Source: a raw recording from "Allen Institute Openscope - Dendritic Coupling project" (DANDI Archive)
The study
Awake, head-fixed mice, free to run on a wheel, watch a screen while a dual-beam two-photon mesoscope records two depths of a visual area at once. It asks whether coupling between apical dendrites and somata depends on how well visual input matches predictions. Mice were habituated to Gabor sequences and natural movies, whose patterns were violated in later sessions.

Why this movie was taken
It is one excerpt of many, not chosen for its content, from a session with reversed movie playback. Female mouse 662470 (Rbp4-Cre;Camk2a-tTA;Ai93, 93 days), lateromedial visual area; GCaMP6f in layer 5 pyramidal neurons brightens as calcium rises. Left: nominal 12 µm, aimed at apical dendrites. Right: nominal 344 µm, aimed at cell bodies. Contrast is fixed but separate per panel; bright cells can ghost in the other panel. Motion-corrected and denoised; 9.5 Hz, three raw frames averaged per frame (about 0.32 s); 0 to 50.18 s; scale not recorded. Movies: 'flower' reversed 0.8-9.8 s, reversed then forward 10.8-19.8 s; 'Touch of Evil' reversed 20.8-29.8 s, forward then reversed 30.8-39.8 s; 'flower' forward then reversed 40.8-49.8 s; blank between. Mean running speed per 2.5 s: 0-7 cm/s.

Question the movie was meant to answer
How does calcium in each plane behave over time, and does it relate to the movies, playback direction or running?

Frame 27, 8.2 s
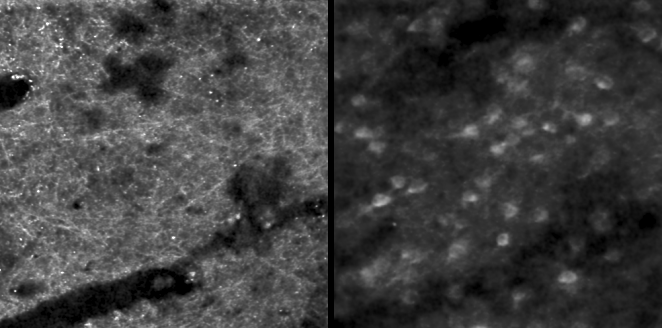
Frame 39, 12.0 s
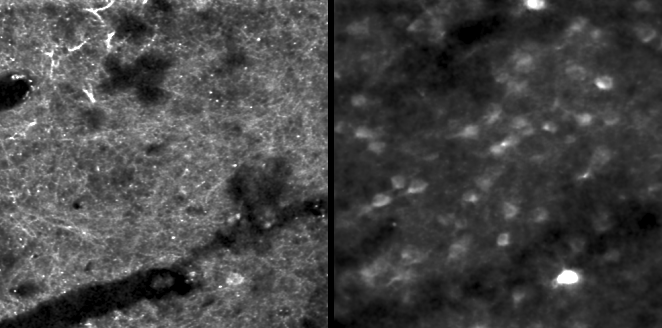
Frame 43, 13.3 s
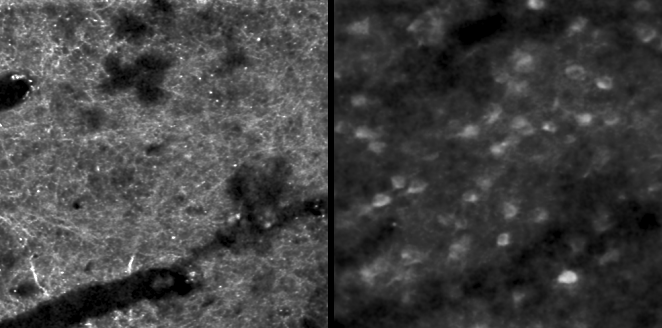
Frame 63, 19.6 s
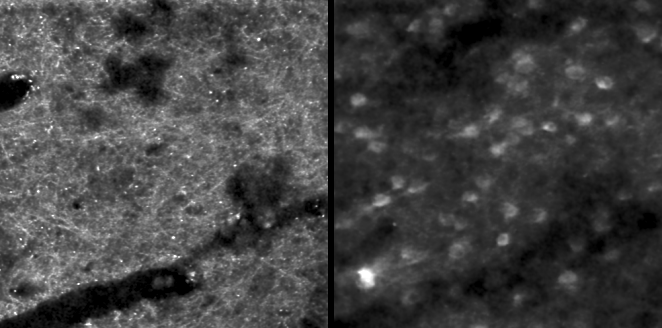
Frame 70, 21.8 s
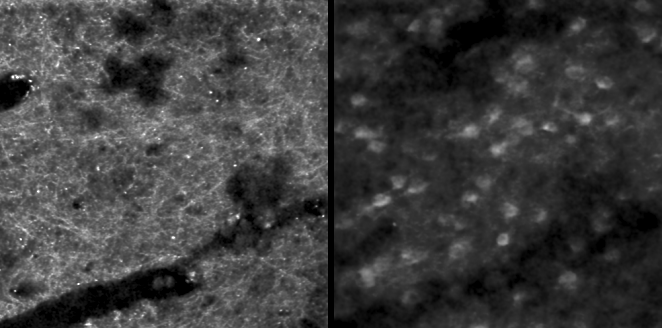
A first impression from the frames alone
One layer 5 neuron bursts at nearly the same delay, about 7.5 s, into two 'flower' clips that were both playing in reverse at that moment. The lower-right soma starts to rise at 8.2 s and is intense at 8.5 s. It is dim at 48.0 s and saturated by 48.6 s. The clips began at 0.8 and 40.8 s, so onset falls about 7.4 to 7.5 s into each, within roughly one frame. If the last clip simply retraces its first half, both moments show the same image content (roughly 1.3 to 1.5 s from the movie's natural start), played backwards. The cell is quiet at the matching delay in the second clip (18.3 to 18.6 s, presumed forward) and in both 'Touch of Evil' clips (about 28.4 and 38.5 s). The summary treated the group events as falling at different points, so this match was missed. Inference: the neuron may prefer a specific moment and direction of the clip. It also fired at 12.0 and 43.6 s, and the match was found after the fact, so chance is quite possible.

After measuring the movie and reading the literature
Neuron flares at matching times in reversed 'flower'
In a mouse watching short movies, one deep cortical neuron and a few other cells lit up at nearly the same delay in two 'flower' clips that were playing backwards by then, but one pair of passes cannot separate a response to the picture from a chance group event, and the same neuron stayed silent in its one repeat test five days later.

The decisive tests come first. Whether this neuron follows a movie frame needs the stimulus files and all repeats of the clip in the session; neither is in this excerpt. The one repeat on another day came out against: five days later the same registered soma stays silent through flower forward-then-reversed, while 23 of 54 registered ROIs are active.

Seen. One layer 5 soma first brightens 7.40 s into fully reversed 'flower' and 7.46 s into forward-then-reversed 'flower', equal at 0.32 s sampling. It is confined to the soma, without image motion or repeated frames. Denoising and three-frame averaging blur timing by about a frame; they could not create the events. Amplitudes are clipped.

Alone, this is weak: four randomly placed onsets give some match in 30% of simulations. But other cells join. Of 45 active ROIs, 11 fire in each of the two second halves and 6 in both; 4 of the 6 match within one frame and all within two, though two of these may be one neuron. The population correlation is 0.46, above all 42 pairs of differing content, and drops to 0.21 (p 0.044) without the six-ROI group. The same delay with other content does not match.

Against this, the group also fires at 11.4-12.6 s, early in the reversed-then-forward clip. The fully reversed clip starts identically by label, yet 0 ROIs fire in both first halves, and the correlation is -0.07. Across three movies, 3 of 7 presumed-identical pairs exceed the differing-content maximum, and 1 of the 4 identical by label alone. The pooled mean is above chance (0.127, p 0.0008; label-only 0.08, p 0.046), but windows are autocorrelated, and a stricter shift test in the main movie gives p 0.056. 'Touch of Evil' second halves correlate without repeated onsets.

So a sparse, unreliable movie-timed response is about even odds, with a recurring spontaneous or state-linked group event the main rival. Running bins of 2.5 s cannot decide. Direction preference is untested. If the clip retraces, which the record does not state, the cell's forward burst at 2.4 s and reversed bursts fit one image with a 0.4 s delay, which would argue against direction preference; this is an after-the-fact fit to one cell.

No paper on this dataset was found. Sparse, timed, variable episodes are known from mouse V1 (PMC8397750). What remains new is only a possible instance in LM layer 5 during reversed playback.

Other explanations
1. Spontaneous or state-linked group event landing at similar delays by chance, about 35%. For: most of the same group also fires at 11.4-12.6 s with a similar pattern (0.66 and 0.57) without a match in clip 1. Five group ROIs correlate even outside the three events (0.41-0.87 among themselves). Against: 1 non-group ROI (157,203) also repeats, and the correlation without the group is still 0.21, p 0.044. Running (2.5 s bins) is 3, 2, 5 and 5 cm/s at the four bursts, inconclusive; pupil not available.
2. Single-cell coincidence with no shared cause, about 12%. Random placement of four onsets gives some match within 0.32 s in 30% of simulations, 11% where content is identical by label; circular shift p 0.06. But several ROIs match.
3. Processing artefact, about 2%: image shifts <=0.22 px, no duplicated frames, fixed contrast, soma-confined rise. The authors' denoising and three-frame averaging blur onset by about a frame but cannot create two near-doublings 40 s apart. Excerpting matters: the 50 s were not chosen for content, but this match was chosen after the fact, with 2 reversed second halves of 'flower' in view.
4. Time-in-clip signal, about 1%: no match at this delay in RF or Touch of Evil.

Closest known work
Nearest: PMC8397750 (opened, passages): V1 neurons answer a repeated natural movie in sparse, precisely timed but stochastic episodes, overlapping between neurons, with gain varying across weeks. Same: few well-timed bursts, shared by cells, absent on a later day. Differs: V1, identical clips, many repeats. Left as new: only that 1 LM layer 5 cell and a few ROIs may do this in the reversed part of a clip.
PMC10619982 (opened, passages): movie-fields in 97% of LGN, V1 and AM-PM neurons, more than 5 per visual neuron; scrambled but no reversed playback found.
PMC8376248 (abstract only): ensembles recur in spontaneous and evoked activity of layer 2/3 visual cortex, partly stable over weeks; fits rival 1.
PMC6974354 (abstract only): layer 5 soma-dendrite coupling independent of visual stimulation.
PMC8295255 (opened, passages): movie responses along rat visual areas; the 'reversal' hits were retinotopic.

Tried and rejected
Motion, focus, duplicates, display scaling: rejected. Time-in-clip signal: rejected. Mirrored forward half against reversed half: flower -0.07 to -0.18 against R2, -0.05 to -0.16 against FR2, so no direction-invariant population pattern; Touch of Evil up to 0.27 and 0.42, not relied on because adjacent halves share slow trends. Cross-day, same ROIs: main flower R2 and FR2 against day-98 FR2 gave 0.08 and -0.01. Other presumed-identical pairs: worms F1-FR1 0.12, flower FR1-F1 -0.01 (rec_15985468); flower F1-FR1 0.28 (p 0.06-0.09), flower RF2-F2 -0.21 (rec_15985180). My earlier use of Touch of Evil as support for visual timing is withdrawn: onsets do not repeat. ROI (298,73) contributed through slow baseline and was dropped.

